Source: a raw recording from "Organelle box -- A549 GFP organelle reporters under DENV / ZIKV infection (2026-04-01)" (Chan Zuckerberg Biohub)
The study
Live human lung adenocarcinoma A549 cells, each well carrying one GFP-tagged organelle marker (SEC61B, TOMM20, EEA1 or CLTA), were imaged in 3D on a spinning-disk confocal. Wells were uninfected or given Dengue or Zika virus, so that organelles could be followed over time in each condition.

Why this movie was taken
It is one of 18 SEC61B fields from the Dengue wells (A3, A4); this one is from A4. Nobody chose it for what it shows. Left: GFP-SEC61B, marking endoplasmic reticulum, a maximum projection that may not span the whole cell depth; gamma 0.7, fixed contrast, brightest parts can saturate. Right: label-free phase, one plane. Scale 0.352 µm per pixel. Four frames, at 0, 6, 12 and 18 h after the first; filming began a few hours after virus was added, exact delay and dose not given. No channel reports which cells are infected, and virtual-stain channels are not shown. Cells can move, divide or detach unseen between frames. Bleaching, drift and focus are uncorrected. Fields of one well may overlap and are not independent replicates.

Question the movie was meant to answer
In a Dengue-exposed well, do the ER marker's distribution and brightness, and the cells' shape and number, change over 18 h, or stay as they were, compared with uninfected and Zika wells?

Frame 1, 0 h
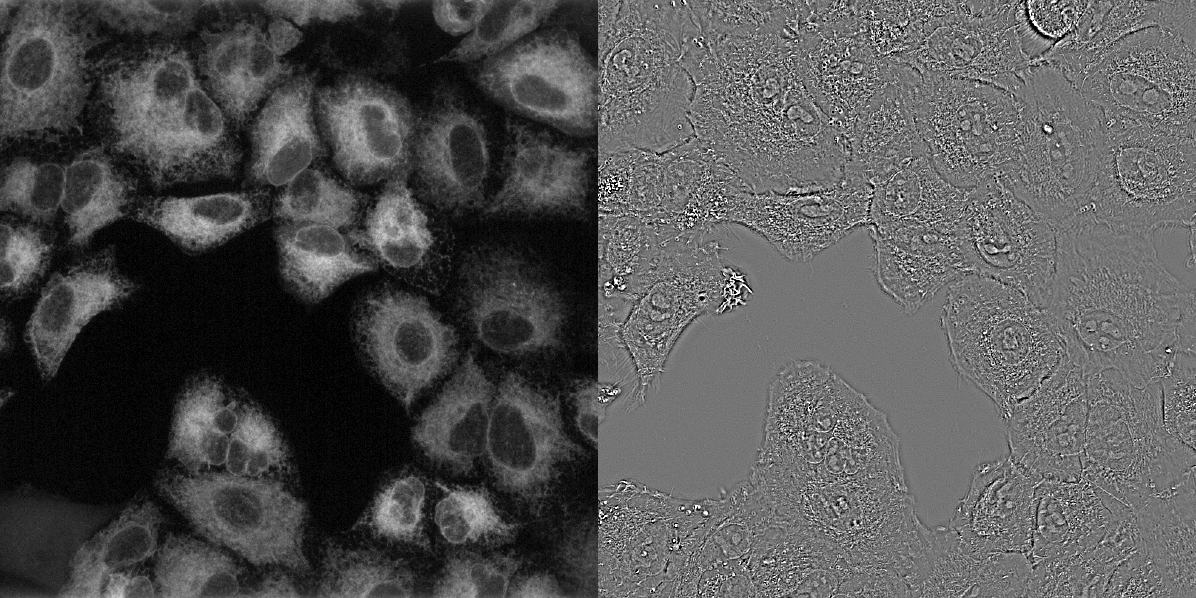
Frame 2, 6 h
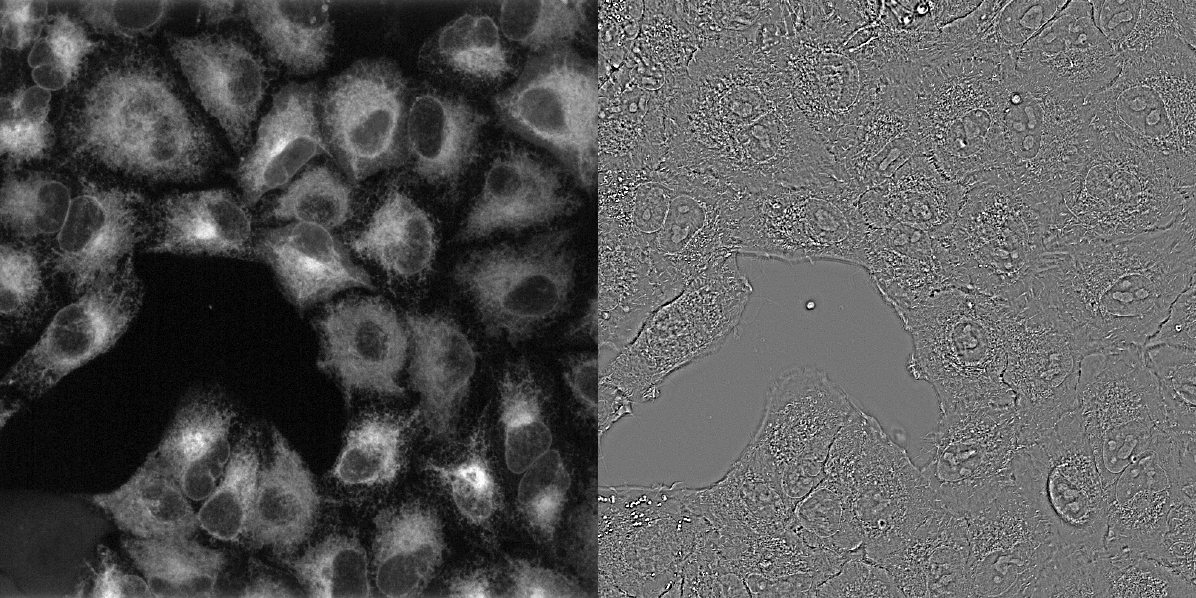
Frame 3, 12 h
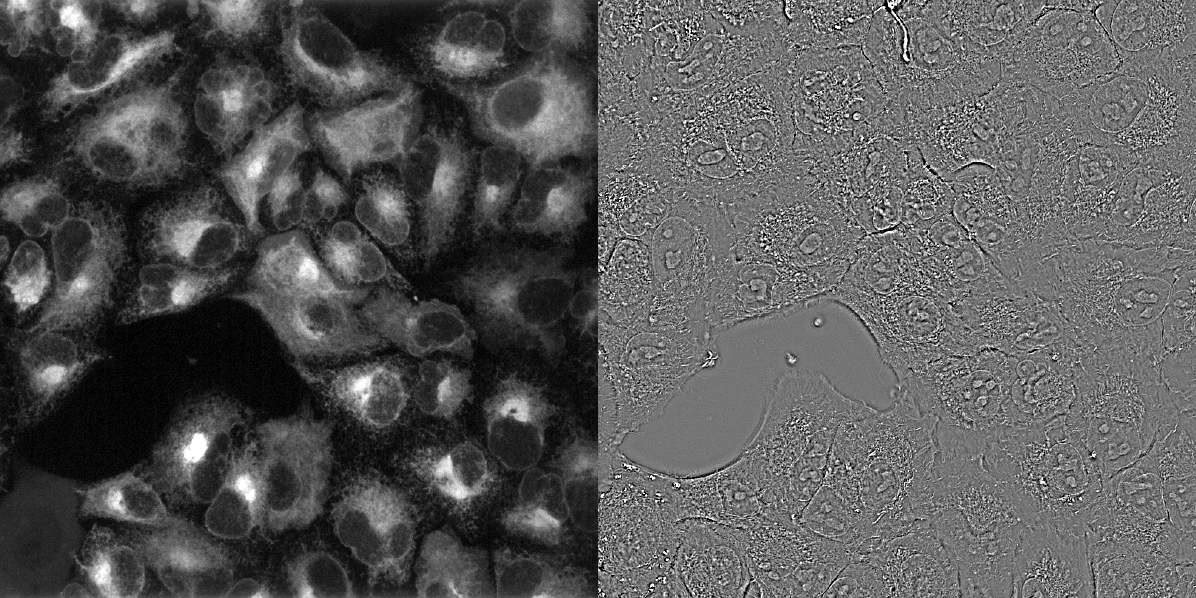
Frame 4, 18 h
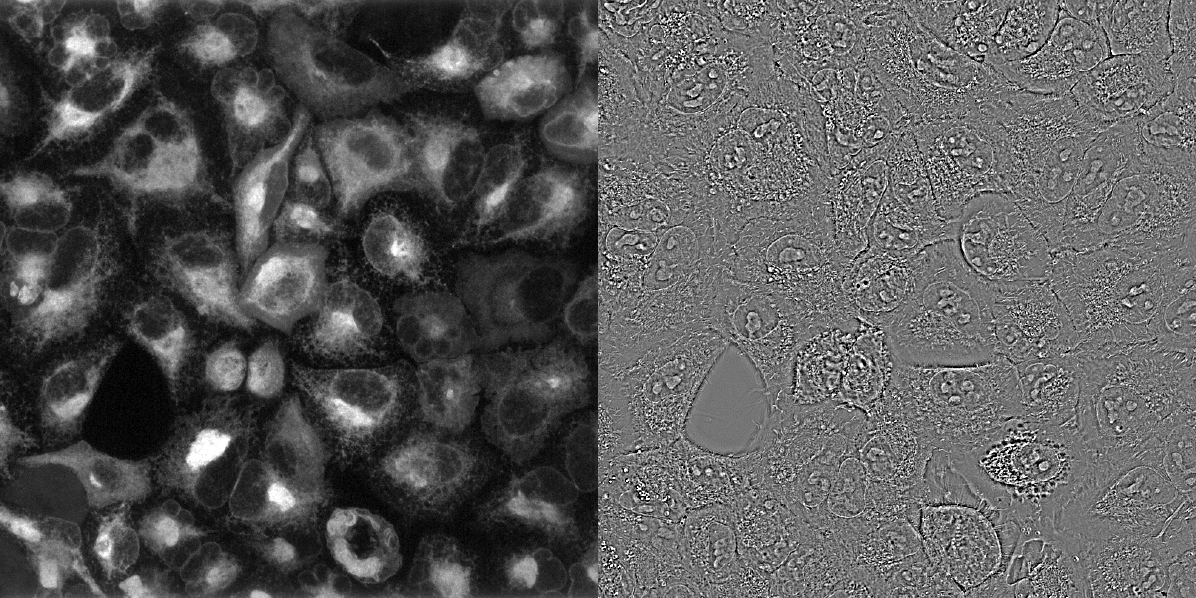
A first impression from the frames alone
A second ER phenotype: smooth SEC61B haze reaching a sharp cell edge. Seen: these cells have an even, non-reticular signal out to straight borders, together with a bright perinuclear region, while most neighbours have lacy edges. At 18 h the polygonal cell's nucleus also looks greyer than the dark nuclei around it. The notes describe haze plus a bright spot in a Zika field, so this may be a shared state that is rarer here. Inference: possibilities are GFP cut from SEC61B, failed tail-anchor insertion, ER sheets packed below resolution, or simply a thicker cell lying partly over others.

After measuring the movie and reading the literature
Smooth ER-marker haze in some virus-exposed cells
In about one in six cells of four virus-exposed fields at 18 h the marker of the endoplasmic reticulum looked like an even haze reaching the cell edge, usually with a bright clump beside the nucleus; about one in fifteen cells in two uninfected fields was also smooth, though none had the clump.

The first reader saw, in a Dengue-exposed field, cells whose ER marker forms an even haze out to straight borders. That is in the pixels: at 12 and 18 h the named cells have smooth grey margins beside lacy neighbours in the same frame. Texture in 17 hazy cells is near the noise level (median CV 0.137).

What cannot be tested comes first. There are no z-slices, no viral stain, no photobleaching, and 6 h gaps prevent tracking. Infection of these cells and the mechanism are inferred.

Is it tied to virus? I scored shuffled, rotated tiles before opening the key. At 18 h haze with a perinuclear clump was found in 25 of 183 cells in four virus-exposed fields and 0 of 75 in two uninfected fields. Haze without a clump was not commoner with virus (8/183 against 5/75). Any haze was 18% against 7% (p=0.02), and at 0 h 7/115 against 2/47. Since clumps occur only in the exposed fields, the first contrast is partly circular. Cells within a field are not independent, the uninfected fields are sparser, and I had already seen the movies. The pattern was not rarer in Dengue than in the single Zika field.

Is it a different state? Smooth uninfected cells are as smooth, and their nuclei as dark. Patches of flat, finely meshed cells were already present at 0 h in the regions where haze later appears. Smoothness alone is therefore ordinary.

Is it soluble GFP? In 16 of 18 measured hazy cells the nucleus is clearly darker than the haze, whereas dim cells labelled throughout give 0.84-1.26. This argues against free GFP in the group. But two of the four cells the reader named have ratios of 1.25 and 1.49. ER lies over those nuclei, so a maximum projection cannot decide for them. A large uninserted SEC61B complex is not excluded by dark nuclei.

Could display or projection make it? Gamma was undone and the haze is not saturated. Projection through a thick cell could smooth the compact 18 h cell; it fits flat spread cells less well.

I put sub-resolution ER in a subset of cells and ordinary variation plus an added clump at 40% each, a chaperone-held pool at 8%, free GFP 4%, projection or overlap 8%.

The record has no paper. The clump is well known (same marker). What is left as new is the smooth remainder around the clump, not described in the passages I read, and not shown here to be caused by virus. Z-slices and photobleaching with a viral stain, scored blind against density-matched uninfected wells, would decide.

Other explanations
(a) Ordinary variation: some cells are smooth anyway and infection adds only the clump: 40%, about equal to the best reading. For: 5/75 uninfected smooth cells at 18 h, matching texture and nuclei, 0 h patches. Because clumps themselves appear only in virus-exposed fields, the 25/183 vs 0/75 difference is partly circular. Against: total haze 18% vs 7%; cells in the Zika patch lose mesh between 6 and 12 h by eye.
(b) SEC61B uninserted, held in a large cytosolic complex: 8%. Not excluded by dark nuclei; no direct evidence.
(c) Free GFP cut from SEC61B: 4%. It should enter the nucleus; dim whole-cell-labelled cells give 0.84-1.26, hazy cells mostly below 0.8. But 2 of the 4 named cells are above 1, so for those two the projection cannot exclude it.
(d) Thick cell, overlap, focus or projection: 8% for the whole pattern, more for the compact 18 h polygonal cell. Against it for flat spread cells: sharp lacy neighbours in the same frame.

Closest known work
Nearest: PMC10754076 (opened, passages): live super-resolution imaging of flavivirus infection; about half of the ER is concentrated perinuclearly. Same: clump. Left as new: the smooth remainder, which the passages read do not describe.
PMC7708840 (opened, passages): Sec61β-GFP in Zika-infected U87 cells; dense perinuclear tubular matrix, minimal effect on relative volume or density of peripheral ER. Same marker; fixed, 48 h; no haze in passages read, and its peripheral result leans against a general peripheral change.
PMC13288479 (opened, passages): West Nile and Zika in A549; ER and replication vesicles gather on one side at the microtubule-organising centre. Same cell type and clump; no haze in passages read.
PMC9640912 (opened, passages): Dengue in U2OS; perinuclear ER signal rises over 20 h; a designed reporter cut by viral protease goes to the nucleus. SEC61B lacks that design.
PMC13577408 (opened, passages): atlastin-2 in Dengue/Zika replication in A549; ER branching lost after depletion. Candidate mechanism only.
PMC6314542 (abstract in search only): dense tubules mistaken for sheets by conventional microscopy.

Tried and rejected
Automatic smooth-area fraction: thresholds below the noise floor; obvious hazy cells hardly passed, so uninformative. Edge widths: no discrimination. Nucleus box of the upper 12 h cell (ratio 1.49) was left out of the a check set because of overlying ER; it is restored in the counts here. One rim box of the lower 12 h cell in a check crosses a boundary (CV 0.471), so its CV is unreliable. Box positions were chosen by eye. Tracking across 6 h steps was not possible. No second Zika movie was opened (one of those listed has no GFP). Search for SEC61β mislocalisation in flavivirus infection found no case.

